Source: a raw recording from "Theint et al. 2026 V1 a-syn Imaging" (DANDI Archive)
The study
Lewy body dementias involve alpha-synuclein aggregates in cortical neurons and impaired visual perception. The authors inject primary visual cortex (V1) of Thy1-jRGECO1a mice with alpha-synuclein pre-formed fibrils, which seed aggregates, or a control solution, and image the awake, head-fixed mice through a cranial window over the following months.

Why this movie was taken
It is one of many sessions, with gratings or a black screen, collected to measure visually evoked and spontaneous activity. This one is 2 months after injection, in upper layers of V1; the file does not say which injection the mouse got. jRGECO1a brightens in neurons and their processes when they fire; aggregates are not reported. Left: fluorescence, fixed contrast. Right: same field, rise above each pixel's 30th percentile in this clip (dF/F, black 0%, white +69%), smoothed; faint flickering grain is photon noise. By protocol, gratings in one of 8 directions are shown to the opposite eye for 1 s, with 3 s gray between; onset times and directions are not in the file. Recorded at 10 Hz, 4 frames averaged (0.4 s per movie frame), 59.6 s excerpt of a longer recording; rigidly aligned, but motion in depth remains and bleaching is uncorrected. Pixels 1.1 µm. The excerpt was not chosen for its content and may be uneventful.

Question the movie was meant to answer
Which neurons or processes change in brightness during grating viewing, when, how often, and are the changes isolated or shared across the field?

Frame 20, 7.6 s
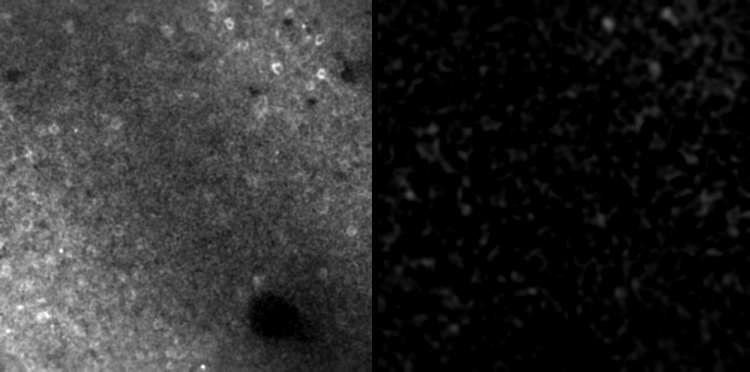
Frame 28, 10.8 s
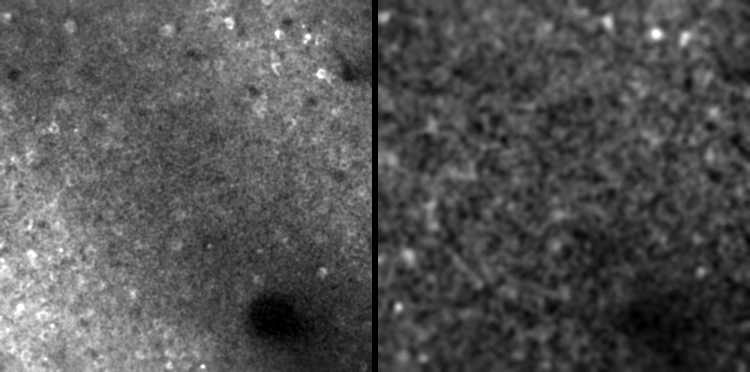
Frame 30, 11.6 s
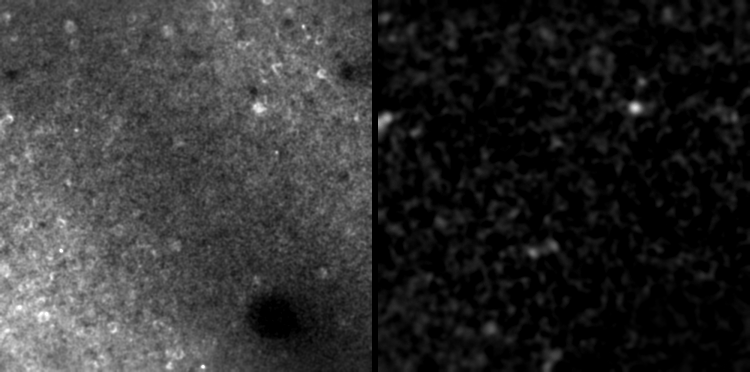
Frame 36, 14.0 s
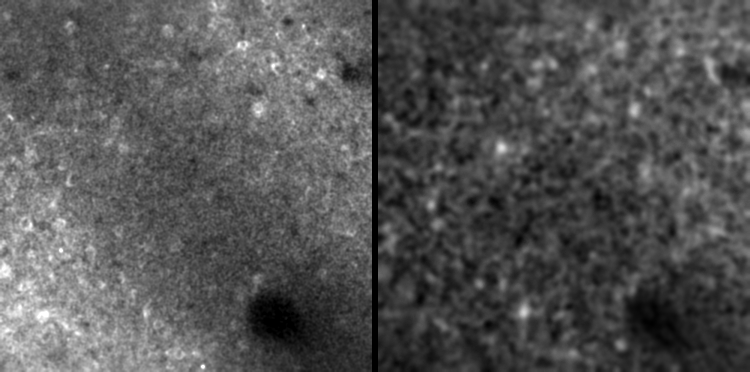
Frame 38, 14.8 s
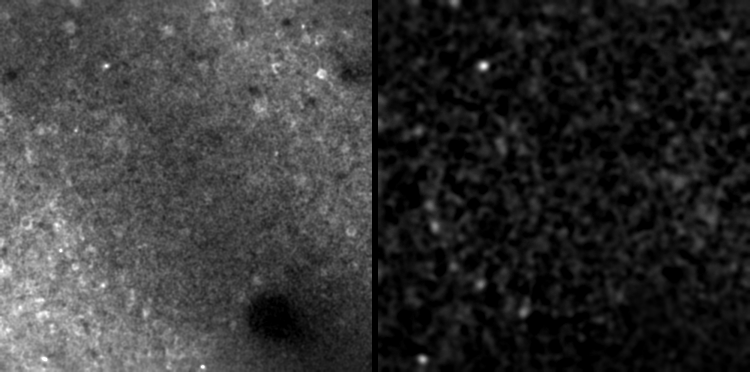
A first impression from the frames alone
Two neurons show a repeatable order and only partly overlapping preferences. Seen: the border soma is already bright at 18.4, 30.4 and about 50.4 s, while neuropil is still building. The partner soma is very bright one frame later, at 18.8, 30.8 and 50.8 s, and outlasts the neuropil. At 6.4-6.8 and 38.4 s the border soma fires without the partner. The border-alone events are 32 s apart, and two of the joint events (18.4-18.8 and 50.4-50.8 s) are also 32 s apart, which is eight 4 s cycles. Inference: a fixed repeating order of eight gratings would make the border cell respond to more directions and earlier, and the partner to a subset with a later, longer discharge. The 12 s spacing (three slots) is not what an orientation-tuned cell would show if directions advanced in equal steps, where the opposite direction should recur at 16 s. This suggests a shuffled but repeated order, or tuning unlike simple orientation selectivity.

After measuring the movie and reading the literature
Two neurons' timing hints at repeating grating order
Two visual-cortex neurons respond to overlapping sets of moving-stripe presentations, one about half a second before the other, and population activity in this recording and one other suggests that the stripes came in an eight-step order that repeats; nothing points to unusual cell behaviour.

Two upper-layer V1 neurons in mouse 967 discharge in overlapping grating slots with different timing. At 3 of 3 joint events the border cell's main rise precedes the partner's by 0.44-0.62 s, and the partner outlasts the neuropil. In 2 of 5 cycle-locked border events the partner gives no large discharge. Phases are tight: border 2.12 s, SD 0.12, n=5; partner 2.59 s, SD 0.04, n=3. The order has a limit: at all three joint events the partner also shows a smaller bump before the border cell, and after 38.4 s it is weakly active.

The decisive check, the stimulus log with the full 10 Hz recording, is not available. I tested the repeating order on the rest of the population. Activity patterns are most alike 32.0 s apart in both random halves of the cells, and the eight-slot excess is significant here (p 0.001-0.002), stronger in mouse 899 (p<0.0001) and absent in the spontaneous movie. It does not depend on the number of cells in those two movies.

Several results weaken it. It is clear in only 2 of 5 grating movies, marginal in one and not significant in two; those three pooled reach only p 0.025-0.03. Five of seven slot pairs are positive here. Counting strong responses per cell gave nothing: 8 of 34 cells repeated against 6.1 expected, p 0.28, though that test also could not see the mouse 899 effect. In three grating movies the smoothed profile peaks at 4 or 20 s.

I therefore claim a fixed, non-equal-step repeated order for this session as likely, and for mouse 899; for all five it is only plausible. Equal steps are disfavoured here because slots four apart are not alike. That slots 12 or 20 s apart are opposite directions is untested.

Could processing have made it? Rigid alignment, four-frame averaging and excerpting cannot create a 32 s similarity, and no frames repeat. Averaging to 0.4 s makes the lead about one frame, so its exact size is soft. Display clipping affects the partner's height and duration. Detrending alters the 12 s lag, not the 32 s lag. Motion in depth was not measured directly, but the vessel shadow is steady and local subtraction keeps the events. Arousal probably adds the large 38.4 and 46 s events.

The cause of the partner's lateness (offset, late phase or sustained firing) is untested. A direct drive from the border cell is unlikely. Tuned responses to eight directions with this indicator are known (PMC6181368); other work randomises each repetition (PMC6448874). The source preprint was unreadable. What remains new is a session detail, and nothing bears on alpha-synuclein, because the injection group is unknown.

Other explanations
1) Random or reshuffled directions with chance agreement. For: per-cell test null (8 of 34 vs 6.1), 2 of 5 movies not significant, 2 of 7 pairs here negative. Against: lag-8 p 0.001-0.002 here, <0.0001 in 899. About 12% for this session.
2) Equal-step rotation (opposite at 16 s). Against: lag-4 excess is negative here (-0.06 to -0.12), and slots 8 and 11, four steps from the partner's slots, give weak responses (4 and 21%). For, elsewhere: 899 has a lag-4 excess with detrending (p 0.003), not without (0.12). About 3% here; order may differ between sessions.
3) Arousal or network state. For: large shared events at 38.4 and 46 s and three cells firing in slots 9 and 11 do not follow the cycle; running and pupil are not available. Against: exact 32.0 s peak. About 10% as main cause; likely contributor.
4) Motion in depth, neuropil leak or repeated frames. Events survive local-ring subtraction; the most alike frames are adjacent in nearly all movies, never 32 s apart; the vessel shadow changes by under 2 grey levels at the events. Depth motion was not measured directly. Under 4%.
5) Border drives partner. Against: fires without it, partner bumps precede it, and 0.4-0.6 s is too long for a direct synapse (established knowledge). Under 2%.
6) Partner as an offset, late-phase or sustained response: not separable without onsets and 10 Hz frames.

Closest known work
Nearest: PMC6181368 (opened): Thy1-jRGECO1a mice, gratings in eight directions, tuned V1 layer 2/3 cells, mostly modulated at 1 Hz, half-decay 110-180 ms. Same: indicator, area, stimulus class, tuned cells. Differs: anesthetized; no pair timing or stimulus order in the passages read. What is left as new: only this pair's timing and the inference of an unlabelled order from a 32 s lag, i.e. a session detail, not new biology.
PMC6448874 (opened): eight directions in random order in each repetition, tuned V1 cells; differs in being random.
PMC8643497 (opened): fibril-seeded mice, awake somatosensory imaging, hyperactivity and synchrony; no gratings found in the passages read.
PMC9072422 (search abstract only, not opened): ON/OFF domains in mouse V1; a lead for timing diversity.

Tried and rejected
Per-cell strong-response repeat test: null in every movie where it could run (main 8/34 cells vs 6.1 expected, 967-3m 3/22 vs 2.7, 967-5m 2/23 vs 5.1, 904 6/30 vs 4.1, spontaneous 5/24 vs 3.6); no cells qualified in 899, so it failed to detect the case that the population test finds strongest and is weakly informative.
Common order across sessions by rotating slot matrices: inconclusive, with a spurious p=0.003 between the spontaneous and a grating movie.
Single-phase trial test: lag 8 p=0.001 here, <0.0005 in 899, 0.09 in 967-3m, 0.85 in 967-5m, 0.92 in 904.
Lag-3 (12 s) excess: p 0.003 without detrending, 0.09 with it.
Smoothed lag profile: in 967-3m, 967-5m and 904 the highest lag is 4 or 20 s, not 32 s.
Left-panel partner traces: saturated.

